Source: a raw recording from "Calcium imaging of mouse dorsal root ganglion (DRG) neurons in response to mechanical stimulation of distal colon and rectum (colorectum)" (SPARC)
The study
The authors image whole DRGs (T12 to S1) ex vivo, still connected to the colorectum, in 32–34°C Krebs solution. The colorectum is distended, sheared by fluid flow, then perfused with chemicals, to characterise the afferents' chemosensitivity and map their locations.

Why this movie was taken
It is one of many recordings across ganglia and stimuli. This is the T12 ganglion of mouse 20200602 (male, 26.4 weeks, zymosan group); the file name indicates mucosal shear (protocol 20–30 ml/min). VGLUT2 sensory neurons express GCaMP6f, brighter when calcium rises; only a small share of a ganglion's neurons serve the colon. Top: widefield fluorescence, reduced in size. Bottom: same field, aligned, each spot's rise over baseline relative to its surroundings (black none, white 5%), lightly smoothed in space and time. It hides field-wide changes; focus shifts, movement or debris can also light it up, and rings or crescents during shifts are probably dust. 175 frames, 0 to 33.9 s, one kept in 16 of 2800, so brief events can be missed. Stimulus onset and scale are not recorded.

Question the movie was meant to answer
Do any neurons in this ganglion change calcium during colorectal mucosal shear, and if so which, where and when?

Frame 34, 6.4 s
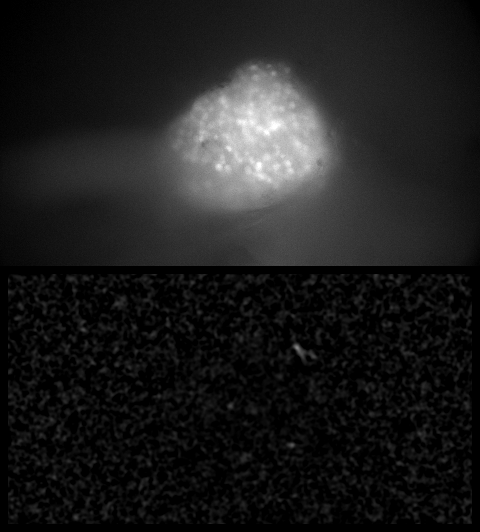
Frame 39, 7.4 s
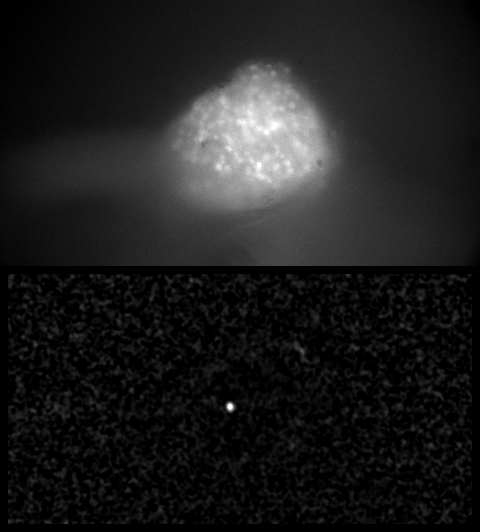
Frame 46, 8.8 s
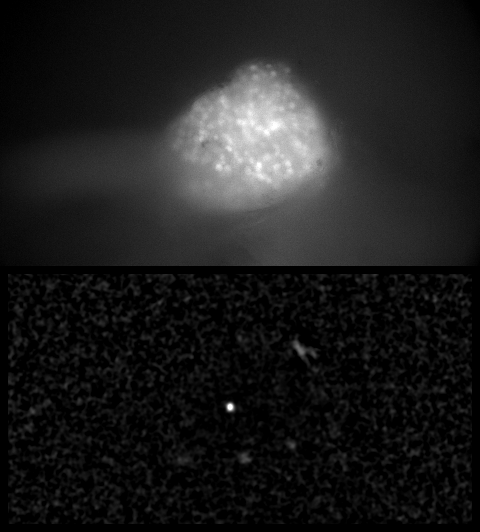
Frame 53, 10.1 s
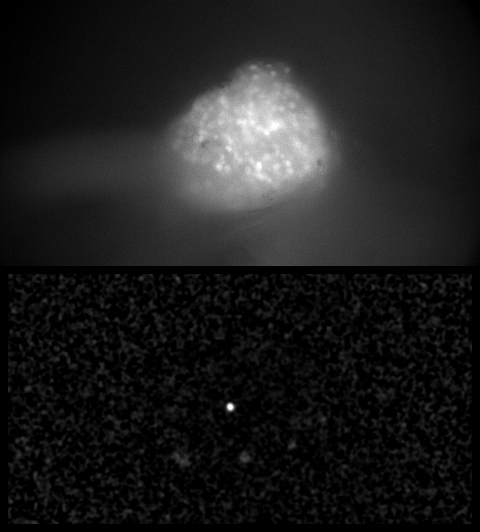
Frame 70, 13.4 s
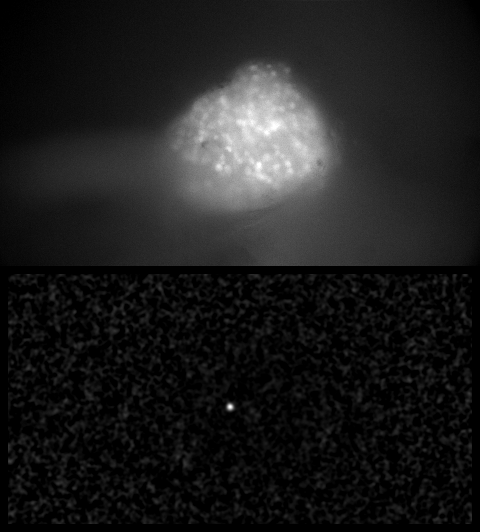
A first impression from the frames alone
One soma holds calcium high for over ten seconds, clears it, then restarts about 27 s later. Frames and notes: this soma rises from 6.2 s and peaks near 11%. It then plateaus unevenly, dipping at 16.4 s and partly recovering by 17.3-17.7 s. It clears by 20-22 s and is up again at the same place at 33.9 s. Established knowledge: mucosal-class afferents usually give brief bursts, and GCaMP6f would not hold one burst this long. Inference: the cell probably fires in long bouts. The summary notes the same soma already raised in a distension recording, which suits an inflammation-promoted bursting or polymodal cell better than a simple shear detector. Slow calcium release or calcium oscillation without spikes remains possible.

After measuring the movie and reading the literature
One sensory neuron switches on for twelve seconds
In a mouse ganglion still wired to the gut, one nerve cell body brightened for about twelve seconds, went quiet and began to brighten again as recording ended; it was also bright at the start of another recording, and we cannot tell whether fluid flow in the gut or the cell's own ongoing activity started the episode.

The decisive tests (spike block, stimulus log, unstimulated recording, saline mouse) cannot be run on these files. One test that could be run, the second shear trial, weakened the idea of purely spontaneous bouts.

The observation itself is real, for one cell in one mouse. In the deposited fluorescence one soma starts brightening at 6.2-6.6 s, peaks at 10.3%, stays above 4% for 11.9 s, and clears by about 20-22 s. In the last two frames it rises again to 3.3% and 4.0% at the same point; none of 600 random positions averaged above 0.82%. It is seen in the upper panel, so the display processing did not create it. Movement is below a quarter pixel and saturation negligible. The plateau is uneven beyond noise, although the dip at 16.4 s alone is weak. The restart is only an onset.

Sustained firing is inferred, not seen. The laboratory reports 1.31 s transients at 0.5 Hz and 1-2 s recovery. The cell's own final fall has a time constant of 1.45 s, and a neighbour's is 0.56 s, although another cell took 4.8 s. Calcium release without spikes remains possible.

What starts the bout is undecided. The same soma was raised 9.5-9.9% at the start of one distension recording, before detectable movement, then fell and stayed flat. That argues for activity outside the applied stimulus, unless it was left over from an earlier one, and against a polymodal afferent. Five of 26 sampled cells in six movies were raised at time 0.

Against a spontaneous origin, motion suggests that flow began near 5-6 s, and the bout began about a second later. In the second T12 shear movie, focused elsewhere, a dim rise of 1.1% appears at the same place at about 5.4-9 s, beyond all 600 null positions; the matching distension movie shows none. Thus 2 of 2 T12 shear trials and 0 of 2 distension trials show a rise at that time. The second case is out of focus, preceded by a smaller rise near 1 s, and begins climbing slightly before the jolt. Bout end at 20 s and restart at 33.7 s do not match the inferred flow. None of the other three clear cells in the main movie starts with it (24.2, 29.4, 32.1 s).

I judge a shear-evoked component over background activity about 50%, mainly ongoing activity 40%, and spike-independent calcium 10%. Zymosan's role is untested, and 27 s is one interval on an uncertain clock.

The nearest opened paper, PMC11017743, already shows ongoing calcium activity in DRG neurons after inflammation. What remains new is a single T12 example with long bout and restart. Its use is as a caution when classifying a cell from one shear trial.

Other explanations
1. Mainly ongoing (spontaneous or gut-motility-driven) bouts, about 40%. For: already active at time 0 in 1 of 3 other T12 movies; restart after probable flow offset; 5 of 26 cells sampled across six movies were raised at time 0, so pre-stimulus activity is common. Against: the timing in 2 of 2 T12 shear trials. 'Time 0' activity could also be left over from an earlier, unseen stimulus.
2. Simple mucosal afferent, silent without shear (included in the 50% only as a minority, about 10%). Against: raised at time 0 of distension, and the restart. Other cells of this movie do not share the timing: of 4 clear active somata only this one starts near flow onset; the others start at 24.2, 29.4 and 32.1 s.
3. Polymodal muscular-mucosal afferent, about 5%, also inside the 50%. Against: flat after about 10 s of the Lyr1 distension movie, although this class responds to all four pressures. A small response during the early decay could be hidden.
4. Spike-independent calcium release or oscillation, about 10%. No measurement here rules it out.
5. Slow decay after one brief burst: unlikely, from tails of 0.56 and 1.45 s; but cell B decays more slowly (tau about 4.8 s), so indicator clearance is not uniform.
6. Focus, motion or debris, under 3%: compact fixed spot, near-flat ring, sub-pixel shifts, same soma in a second recording.
Probabilities are my judgement.

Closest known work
Nearest opened: PMC11017743, spontaneous calcium activity in L4 DRG neurons: 31.5% of cells after CFA against 10.2% in controls, silenced by lidocaine on the nerve. Same: prolonged observation of unstimulated DRG activity with GCaMP after inflammation. Differs: GCaMP6s, in vivo, hind paw, with a block test that is absent here.
PMC7991386 (opened): same laboratory, preparation type and shear/distension tests including thoracolumbar ganglia; long bouts not described in passages read.
PMC6513768 (opened): 791 colorectal afferents in L5-S1, 1-2 s recovery and summation above 0.5 Hz; no T12 and no inflamed group in passages read.
PMC11017746 (not opened, abstract): review of spontaneous activity in sensory nerves.
PMC12140901 (not opened, abstract): clustered firing of adjacent cells after nerve injury; only one cell is at issue here.
Left as new: one example, in a T12 ganglion connected to the colorectum, of a bout near 12 s with a restart. No general result.

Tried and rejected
- First trace used the wrong panel offset and showed nothing; corrected in a check, which recovered the four visible cells.
- My earlier statement that the other focal layer held no comparable event was wrong: a dim rise exists in Lyr2 shear. I lowered the spontaneous reading from 60% to 40% for this reason.
- Null for that rise: in a check the target's 1.00% exceeded the 99th percentile (0.65%) but not the maximum (1.75%). That null did not exclude an active spot at (241,158), which I think caused the maximum; with all active spots excluded the maximum is 0.37%.
- Motion correlation between layers is about zero, so I treated them as separate trials.
- Dating the stimulus: jitter before/during/after is 0.040/0.062/0.035 (p=0.014 and 0.001) in main, 0.034/0.059/0.036 in Lyr2 shear, and 0.054/0.075/0.052 in T13 shear, where the onset is not significant (p=0.06). Automatic onsets scattered: 4.29, 5.26 and 1.56 s.
- Onsets of other cells do not cluster at the probable stimulus onset. Distension onsets may be contaminated by motion.
- 16.4 s dip alone: weak. Polymodal reading: not supported.

